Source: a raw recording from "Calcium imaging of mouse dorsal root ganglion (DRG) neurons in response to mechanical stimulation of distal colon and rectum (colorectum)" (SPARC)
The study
The authors harvest mouse colorectum, spinal nerves and attached DRGs, keep them in warm Krebs solution, stimulate the colorectum mechanically or chemically, and image whole ganglia to characterise colorectal afferents and locate them.

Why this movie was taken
It is one of many recordings, made across ganglia, mice and stimuli, and was not picked for what it shows. It films the T13 ganglion of a male mouse, 18 weeks, zymosan group. VGLUT2 sensory neurons express GCaMP6f (brighter when calcium rises). The stimulus, read from the file name, is probably graded colorectal distension (15 to 60 mmHg); onset times are not recorded. Only a small share of a ganglion's neurons serve the colon. Top: widefield fluorescence, reduced in size. Bottom: same field, aligned, each spot's rise over its baseline relative to its surroundings (black none, white 4%), lightly smoothed in space and time; it hides field-wide changes, and movement, focus shifts or debris can light it up. Rings or crescents there when tissue shifts are probably dust. 175 frames over about 35 s, one kept in 12, so brief events can be missed. Scale unknown.

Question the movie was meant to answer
Do any neurons in this ganglion change their calcium signal during the stimulus, and if so where and when?

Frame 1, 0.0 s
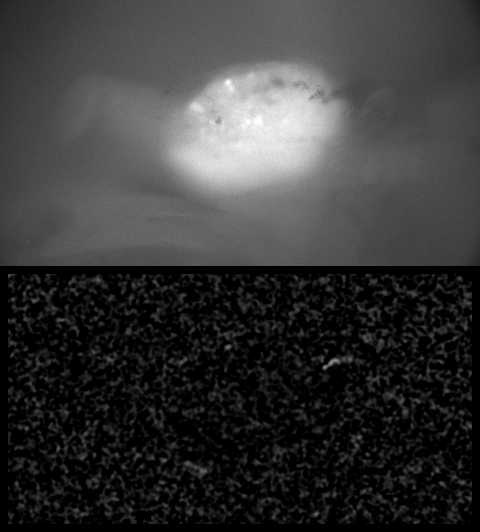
The T13 dorsal root ganglion holds the cell bodies of sensory neurons, each with one axon branch to the periphery and another to the spinal cord. Its colonic afferents, known from other work to travel mainly in the splanchnic nerves, have endings in the gut wall. Stretch there opens mechanosensitive channels and, if depolarisation is large enough, triggers spikes that travel toward the cord. When spikes invade the soma, voltage-gated calcium channels open and GCaMP6f brightens within a fraction of a second, then fades more slowly as calcium is cleared. The probable distension tests which few VGLUT2 neurons serve the colon and at what pressure they fire; zymosan, often used to inflame the colon, may have sensitised them.

For now the ganglion shows no convincing response. A few somata near its upper left and centre stand out, which could reflect high resting calcium, strong GCaMP6f expression or shallow position; the diffuse glow below is probably pooled light from deeper, unfocused neurons. One bright upper-left soma coincides with a faint spot in the change map, too weak to separate from slight movement. The stronger curved streak follows dark material at the ganglion's right margin, so tissue shift is likelier than neuronal firing.

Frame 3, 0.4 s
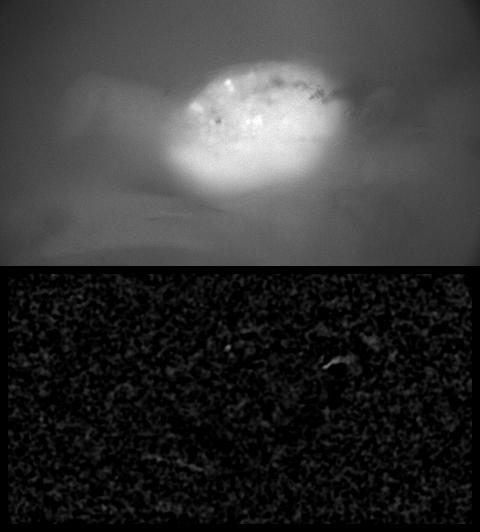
The ganglion's neurons still show no clear calcium response over these 0.4 s. The bright upper-left soma keeps its small spot in the change map. It looks slightly more distinct mainly because the surrounding noise has dropped, probably from the time smoothing near the start of the recording. A spot that stays level fits either a neuron holding slightly raised calcium, perhaps from ongoing firing, or a very bright cell slightly displaced from its baseline position. A clear rise and slower decay in this soma alone would favour firing.

The streak at the right margin persists as a thin arc beside dark material, and a faint line now follows a tissue fold below the ganglion, where no somata are seen. Signals along edges both inside and outside the ganglion strengthen the case for a small tissue shift. Either distension has not begun, or it has not yet driven detectable spiking in the visible neurons.

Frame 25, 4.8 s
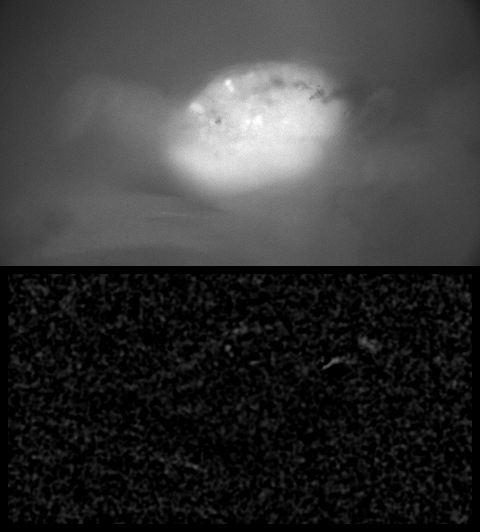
One deep neuron on the right side of the ganglion may have fired briefly, but no sustained response has developed. A round spot brightens there from about 2.0 s, peaks at 2.4 to 2.6 s after only a faint hint at 1.0 to 1.8 s, and is gone by 3.4 s. It is broader and softer than the sharp somata, as expected of an out-of-focus cell body. A short burst could raise somatic calcium, and in ganglia prepared this way somatic GCaMP6f usually returns to baseline within 1 to 2 s (PMC6513768). From 3.0 to 3.6 s a fainter spot stands nearer the ganglion's centre. Both are present together at 3.0 s, so one drifting particle cannot explain them; a second neuron firing weakly, or a focus shift, is likelier. Repeated brightening at either fixed place would favour neurons.

The bright upper-left soma still shows no clear rise and decay, which weakens the case for evoked firing there. The right-margin streak and lower fold persist, and the ganglion's upper edge shows faintly at times, so slight tissue movement continues. Nothing yet links the brief spots to distension.

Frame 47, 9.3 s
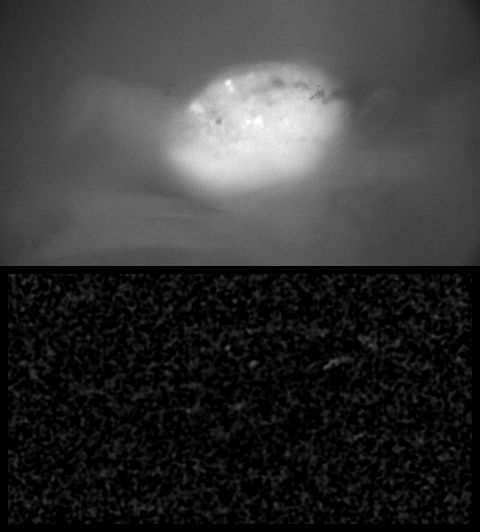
A few neurons may have fired weakly here, but the ganglion still mounts no sustained response. A broad, soft patch near its centre, just below the bright central somata, brightens at 5.4 to 6.6 s and is largely gone by 7.0 s. It lies where the faint spot stood at 3.0 to 3.6 s, and repeated brightening at one place favours an out-of-focus soma firing twice. A fainter patch up and to its right brightens with it. Shared timing could mean common input, but a focus shift could also lift both.

Two smaller spots are sharper. One, just above the bright central somata, rises from 5.6 s to a peak near 6.4 s and returns in the same place at 9.3 s; the other, on the central somata themselves, shows briefly at 8.2 to 8.4 s. Each reaches only about 1%, so a very few spikes in two nearby neurons would suffice.

The strongest signal, strengthening at about 7.0 and again at 8.4 to 8.9 s, lies beyond the ganglion's right margin, where no somata are resolved. As it strengthens, the margin streak weakens, suggesting that the tissue rocks back and forth. The upper-left soma's spot also fades at those times, favouring displacement over ongoing firing. The rocking could be transmitted gut movement or bath flow; it does not establish distension onset.

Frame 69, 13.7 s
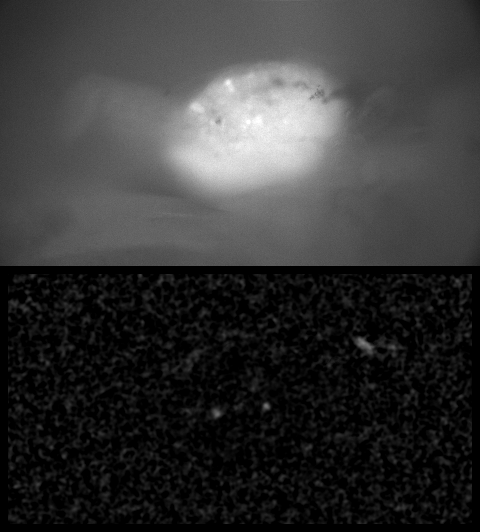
Several neurons in the middle of the ganglion now brighten in turn, though each only weakly. The small spot above the bright central somata, which returned at 9.3 s, lasts until about 10.3 s, and the one on the central somata shows again at about 10.9 s. Both recur at fixed places, as somata firing a few spikes would.

The longest signal comes from a neuron in the left-centre, below the sharp somata. Its compact spot emerges from about 11.5 s, is clear by 11.9 s and stays in place through 13.7 s, with a rise of about 1%. A rise held for two seconds fits repeated spikes adding calcium faster than the soma clears it. A smaller spot below and to the right of the central somata joins at 13.1 to 13.3 s and is strengthening at 13.7 s.

Movement still calls for caution: from 12.3 s the patch beyond the right margin strengthens while the margin streak fades, as in the earlier swing, and the upper-left soma's spot fades too. The left-centre spot precedes that swing, however, so displacement is not its likeliest cause. Gut stretch could produce both movement and firing, but no onset is established.

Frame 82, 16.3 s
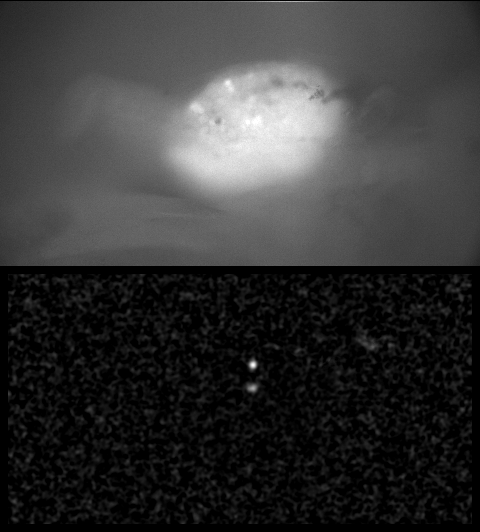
Two neurons in the middle of the ganglion now give the most convincing calcium responses so far. One matches the bright central somata; it rises from about 13.7 s, is clear by 14.1 s and stays in place through 16.3 s at about 2%. The other, just above it, shows at 15.1 s, then climbs steeply to a peak near 3.5% at 16.1 s and is just turning down by 16.3 s. Both sites flickered earlier, so these are probably the same two cells firing harder. A compact, fixed signal with a fast onset fits a spike burst opening somatic calcium channels, while the slower plateau in its neighbour fits steadier firing. Their different onsets argue against one shared focus shift, and both persist at 16.3 s as the patch beyond the right margin fades.

The left-centre neuron falls from 13.9 s and is nearly gone by 14.7 s, after more than two seconds of signal and before that patch fades, so it does not follow the tissue. The spot below and to the right of the central somata dips near 14.3 s, recovers, and lasts until about 15.3 s.

From about 13.9 s the ganglion is also very slightly displaced. Staggered onsets during a small, held displacement could reflect different stretch thresholds as pressure climbs, but spontaneous firing remains possible without a known stimulus onset.

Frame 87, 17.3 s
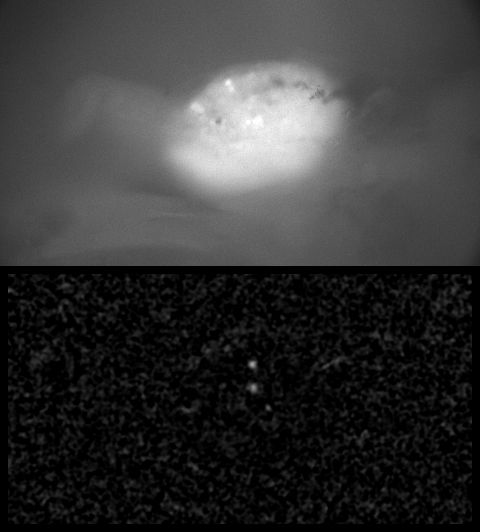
The two central neurons now follow different calcium time courses, strengthening the case that each reports its own firing. The upper one, past its 16.1 s peak, halves by about 16.9 s, then levels off well above background. That fits an initial spike burst giving way to slower firing, so that clearance outpaces entry until a lower balance is reached. Adaptation to held stretch could do this, but so could a spontaneous burst ending with a slow calcium tail. Its lower neighbour, matching the bright central somata, strengthens slightly to 16.7 to 16.9 s, as expected of steadier firing, then loses over a quarter of its signal by 17.3 s.

That loss begins as the tissue swings back: the patch beyond the right margin, which lingered until 16.9 s, gives way to the margin streak by 17.1 s and the slight displacement ends. Both neurons stay in place through this reversal, so movement alone is an unlikely cause of their signals; easing stretch could instead be reducing their firing. A small spot below and to their right emerges at 17.1 to 17.3 s, slightly lower than the one seen at 13.1 to 15.3 s. It appears with a faint curved mark farther left, so tissue moved against dust is likelier than firing.

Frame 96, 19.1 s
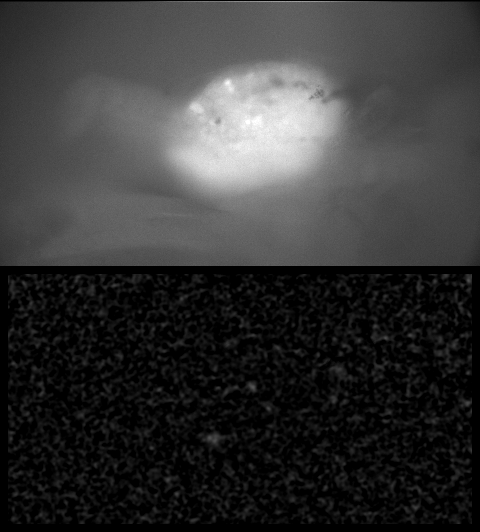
The two central neurons are losing their calcium signals, probably because firing has slowed or stopped and the somata are clearing calcium faster than it enters. The upper one falls first, nearly to background by 18.1 s, returns weakly at 18.5 to 18.7 s and is lost by 19.1 s. Its lower neighbour declines more slowly and still holds nearly half its peak signal. The upper neuron's plateau was therefore brief, so slower firing in a new balance is no longer well supported. A short burst, or adaptation to stretch, fits better.

The spot below and to their right strengthens by 17.7 s, stays clear to 17.9 s and fades after 18.1 s. It keeps its slightly lowered position and has faint curved companions to the left, where no neuron has fired, so fixed dust against the shifted tissue is the likelier source, though a weak burst is possible. Tissue movement intensifies: a patch beyond the right margin flares at 17.7 and 18.5 s while the streak persists, so focus change could contribute to the fading and to the 18.5 s flicker. A broad patch in the lower-left ganglion grows from 18.5 to 19.1 s, either a deep neuron beginning to fire or the same shift.

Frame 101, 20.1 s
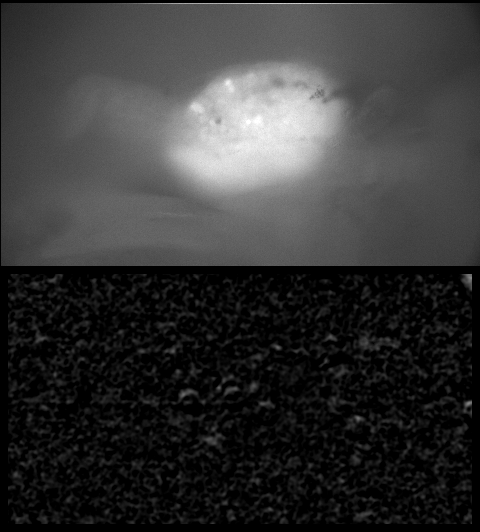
The ganglion recruits no convincing new neuron over this second; most of the change comes from a tissue shift. Two arched signals appear in its left half, one near the left edge from about 19.7 s and one beside the central somata from about 19.3 s, and sharpen by 20.1 s. Each has a dark underside, and the ganglion's position in the aligned field shifts as they form. Fixed dust left behind by moving tissue explains this better than firing.

The broad lower-left patch stays in place but does not climb, dimming slightly after 19.5 s. A deep neuron could be holding modestly raised calcium, though without continued growth the case for a new burst weakens. The lower central neuron keeps its faint trace, consistent with calcium still being cleared or with sparse firing. Its upper neighbour glimmers weakly at 19.7 to 19.9 s, which could be a few more spikes, but the movement makes this uncertain. Weak spots beyond the right margin lie outside resolved somata and probably share the tissue shift.

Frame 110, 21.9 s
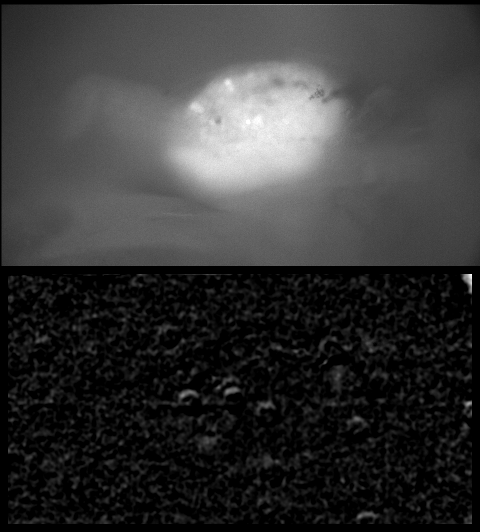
One deep neuron in the lower-left ganglion may be responding, while the central response fades. The broad lower-left patch reaches its peak near 20.5 to 20.9 s, about 1% above its surroundings, then begins to fall, while the arches go on sharpening. A rise over about two seconds followed by a decline in nearly the same place, out of step with the displacement, fits a blurred soma firing and then clearing calcium, although a changing focus could still contribute. The lower central neuron's trace sinks close to background by about 21.7 s, and its upper neighbour does not return.

The two arches in the left half sharpen further. Similar ones now stand beyond the ganglion's right margin and in tissue well below it, where no somata are resolved, and this shared shape supports fixed dust exposed by a sustained tissue displacement. A smaller one lies just below and to the right of the central somata, where a spot stood at 13.1 to 15.3 s, so firing there cannot now be separated from movement.

A soft patch inside the right edge, beneath the dark material, appears by 20.5 s and persists to 21.9 s, while the patch outside that margin peaks near 20.9 s and fades. Its elongated shape and nearby moving edge make displacement likelier than a deep neuron. Gut distension could be shifting the tissue, but this does not establish its onset.

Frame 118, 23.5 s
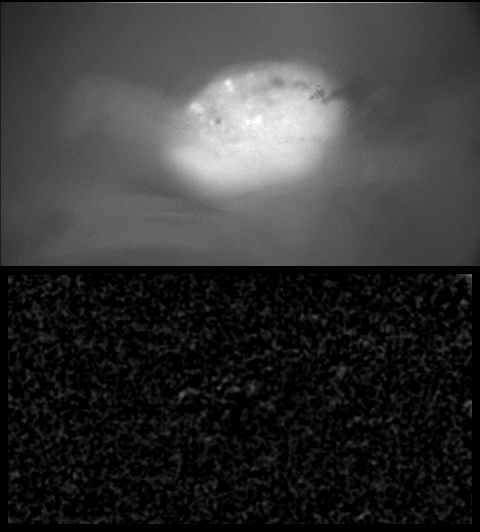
The ganglion settles back toward its earlier position, and most of the apparent activity disappears with that movement rather than with calcium clearance. The arches, the patch outside the right margin (which had flared at 22.9 to 23.3 s) and the elongated patch inside the right edge all weaken sharply between 23.3 and 23.5 s. Separate neurons would be unlikely to clear calcium in such synchrony, so displacement explains the right-edge patch better than a deep neuron. The lower-left patch behaved differently: it had already faded by about 22.7 s, while the ganglion was still held out of place. That supports, without proving, a deep neuron whose calcium rose and was cleared.

The lower central neuron, beside the bright central somata, brightens faintly again at 22.3 to 22.7 s and more clearly at 23.3 to 23.5 s. It could be firing sparsely, with each spike admitting a little calcium. The later rise coincides with the shift, so the case would be stronger if it held while the tissue stays still. No distension onset or offset can be inferred.

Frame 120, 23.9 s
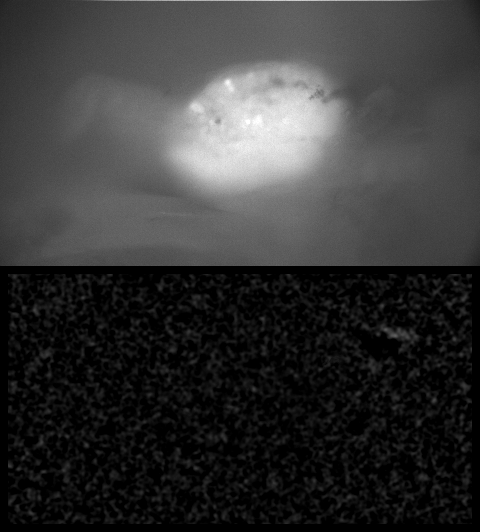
One neuron may still be firing sparsely, while the rest of the ganglion is quiet. The faint spot at the lower central neuron dims as the tissue returns but remains slightly above the noise at 23.7 to 23.9 s, after the left-half arches have gone. A spot that outlasts the dust marks at a known active site fits a few spikes, or calcium not yet fully cleared, better than displacement alone. It is only just detectable, so this stays tentative.

The only strong new signal lies beyond the ganglion's upper right margin, in tissue with no resolved somata. It appears at about 23.7 s as a slanting streak and strengthens slightly by 23.9 s, with a dark patch deepening directly beneath it. Paired gain and loss are expected when a tissue fold or fixed dust shifts against its baseline position, whereas a firing neuron would brighten without such a partner. Nothing here marks distension starting or ending.

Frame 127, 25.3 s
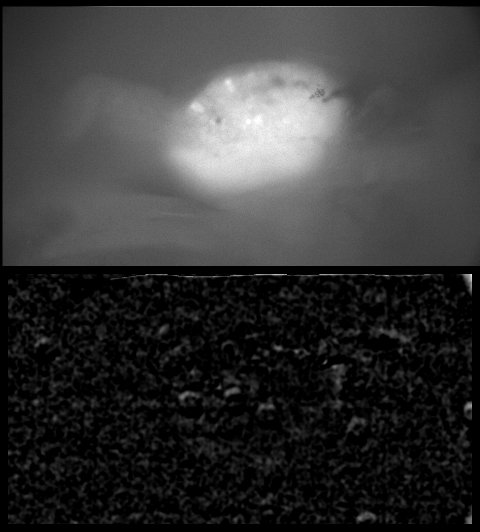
The ganglion is jerked abruptly between 25.1 and 25.3 s, and no neuron shows a convincing calcium rise with it. Arches with dark undersides return in the left half and near the centre, while others appear inside and outside the right margin and far below the ganglion, where no somata are resolved. The realigned field drops at the same moment, so the tissue has moved away from stationary dust. Faint crescents at the left-half sites at 24.9 s, lying slightly lower, may reflect a smaller movement the opposite way. The elongated patch below the dark material also returns, further weakening the deep-neuron reading.

Before the jerk the lower central neuron stayed faintly raised, most clearly at 24.1 to 24.5 s with the tissue nearly still, and fell back by 24.9 s. That fits sparse firing followed by clearance, though the rise is close to the noise. The upper neuron is silent, and the shift could mask weak firing in either. A gut contraction or pressure step could tug the attached nerve and ganglion, but so could bath movement, so distension timing remains unknown.

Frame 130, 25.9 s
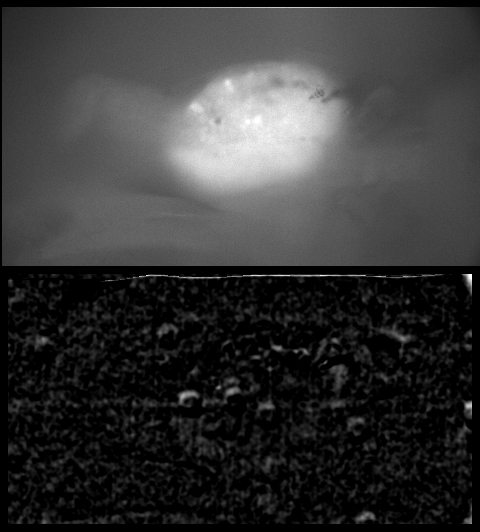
The ganglion is being held in its displaced position, and still no neuron shows a clearly separable calcium rise. The arches that arrived with the jerk strengthen mainly by 25.5 s and then nearly level off, without the decay a brief spike burst would give. Sustained firing could also hold a plateau, but the arches keep their dark undersides and have counterparts far outside the ganglion, where no somata are resolved. Thin lines along the dark material at the upper right of the ganglion also fit shifted tissue edges. The lower central neuron's site is faintly raised at 25.5 to 25.9 s, which could be more sparse firing but is too weak to separate from movement.

A small mark persists just above the arch beside the central somata; it levels off with the arches, so displacement is likelier than firing. A faint, broad patch emerges in the lower-left ganglion by 25.9 s, but it lies below and to the left of the one that grew at 18.5 to 19.1 s, whose own place stays dark. It is therefore probably another mark of the shift, and says little about that earlier candidate neuron. A lasting pull from distended gut could hold the ganglion this way, but that is a guess.

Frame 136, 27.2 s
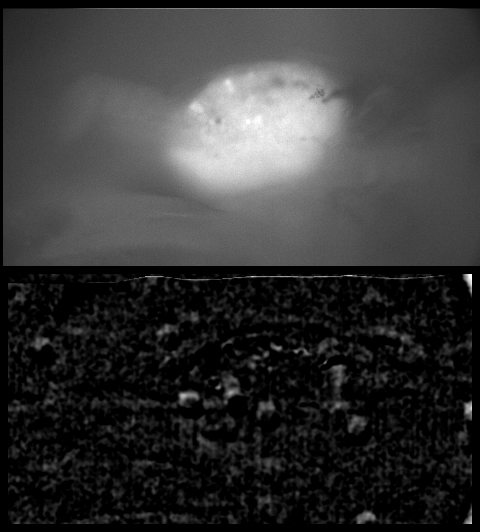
One neuron may fire briefly while the ganglion settles further into its displaced position. The upper central neuron, which peaked at 16.1 s, brightens in its own place from about 27.0 s and is clear at 27.2 s. The arches stay nearly level over the same moments, and no other spot in the ganglion rises as much, so a few spikes are likelier than movement. The rise is small, however, and lies close to shifted tissue edges. The lower central neuron's faint signal sinks into the background by about 26.6 s.

Elsewhere nothing can be separated from movement. The arches in the left half and beside the central somata persist, but the dark areas beneath them widen and deepen, mostly from 26.6 s. A counterpart beyond the left side of the ganglion also gains a dark underside. Firing neurons would not produce this matched loss in tissue without resolved somata, so slow creep of the ganglion past stationary dust fits better. Thin lines now trace its upper edge, as a further small shift would produce. The small mark above the central arch broadens and merges with it by 27.2 s, and the lower-left patch spreads without forming a compact source. Sustained gut tension could cause the creep, as could tissue relaxing after the jerk.

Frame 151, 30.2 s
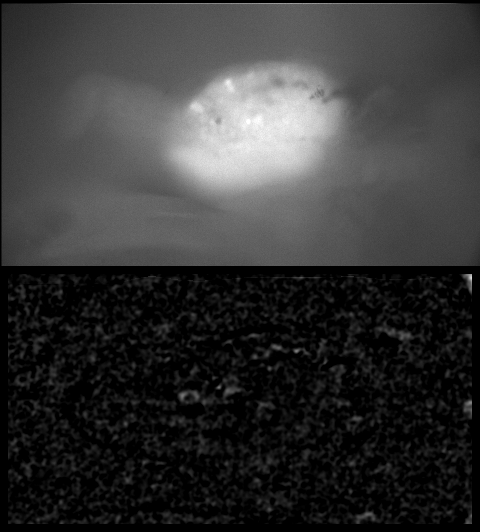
The upper central neuron's brief signal fades between 27.4 and 27.8 s while the ganglion is still held out of place, so it rose and cleared independently of the pull. That fits a few spikes followed by calcium clearance. No other neuron shows a calcium rise of its own.

The ganglion creeps a little farther until about 27.6 s, stays there to about 30.0 s, then springs most of the way back by 30.2 s. The arches, the mark above the central arch, the elongated patch inside the right edge and the patches outside the ganglion hold nearly level throughout, then fade together within 0.4 s as the aligned field returns. Sustained firing could hold a plateau, but independent neurons would not clear calcium in step with tissue without resolved somata. The left arch shrinks to a faint ring, as expected of stationary dust nearly back in register.

The later lower-left patch also holds and then vanishes with the recoil, so it was displacement rather than a deep neuron. A sudden drop in gut tension could release the ganglion this way, but so could slipping tissue; distension offset is not established.

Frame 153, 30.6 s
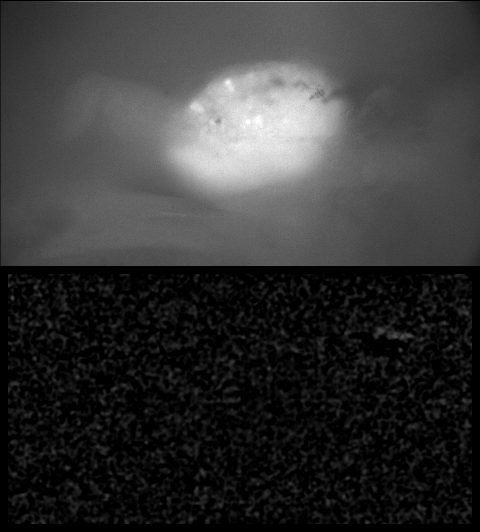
The ganglion finishes its return to rest, and its neurons are quiet. The left ring and the central arch are already faint at 30.4 s. By 30.6 s the ring is lost in the noise and only a trace of the arch remains, while the lines along the upper edge and dark material have also gone. Somata that had fired strongly during the long displacement would probably leave calcium tails fading at their own pace over a second or so. None appears, at the two central neurons or elsewhere, so the pull probably hid no large, lasting response, although weak or earlier firing could have been missed.

Only the slanting streak beyond the upper right margin persists, with the dark patch beneath it deepening. The same pair appeared at 23.7 to 23.9 s, after the earlier return, so a tissue fold there probably settles slightly out of register after each recoil. Without resolved somata, it is not evidence of firing, and distension offset remains unknown.

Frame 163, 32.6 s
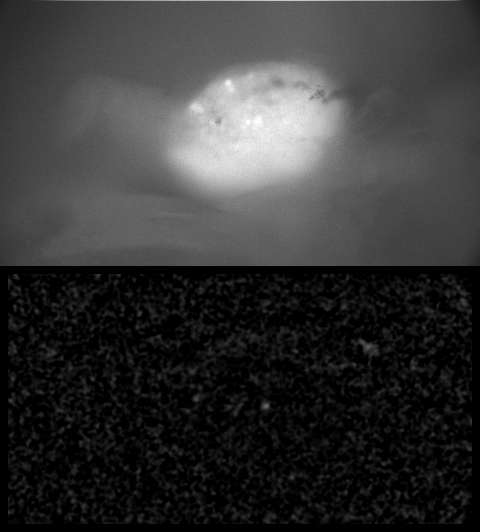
One neuron just below and to the right of the bright central somata begins to brighten, most likely because it is firing. Its spot is barely above the noise from about 31.2 to 32.2 s, then rises sharply at 32.4 s and is compact and clear at 32.6 s. Such a step fits a short spike burst opening somatic calcium channels, and the spot lacks the dark partner that marked the displacement arches. It lies where a compact spot showed at 13.1 to 15.3 s, so this may be the same cell firing again. An arch also occupied nearly this place during both displacements, so dust cannot be dismissed on position alone, but the other arches do not return with it. A fainter left-centre spot barely exceeds the noise.

The tissue also moves at that moment: the slanting streak beyond the right margin, steady for over a second, shrinks to a small patch and loses its dark underside by 32.6 s. A shift could therefore have contributed. Persistence in place, followed by a smooth decay, would favour firing; distension timing remains unknown.

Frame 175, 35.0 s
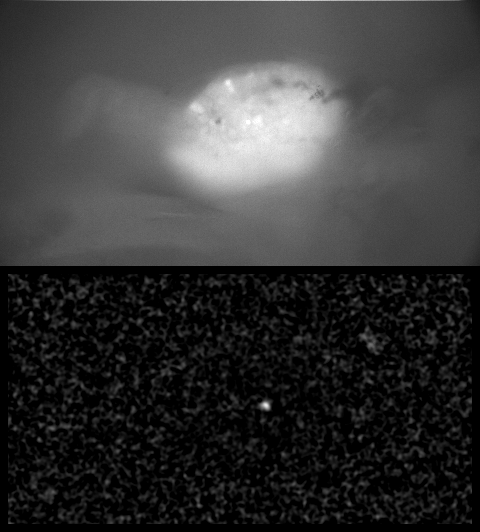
One neuron just below and to the right of the bright central somata now gives the most sustained candidate response since the two central neurons fell silent. Its compact spot stays in place from 32.6 to 35.0 s, strengthening by 33.4 s and then nearly level, at about 2% above its surroundings. Such a plateau fits repeated spikes admitting calcium about as fast as the soma clears it. The signal looks stronger at 35.0 s, but the background noise rises too, probably because smoothing has fewer frames at the recording's end, so this is weak evidence for faster firing.

Meanwhile the slanting streak is gone after 32.6 s, and the patch beyond the right margin vanishes at about 33.8 s and returns by 34.6 s while the spot holds, so the shift suspected in the last note is now an unlikely cause. The recording ends before any decay. Steady firing without adaptation could come from a stretch-sensitive colonic afferent, but without stimulus timing spontaneous activity remains equally open.

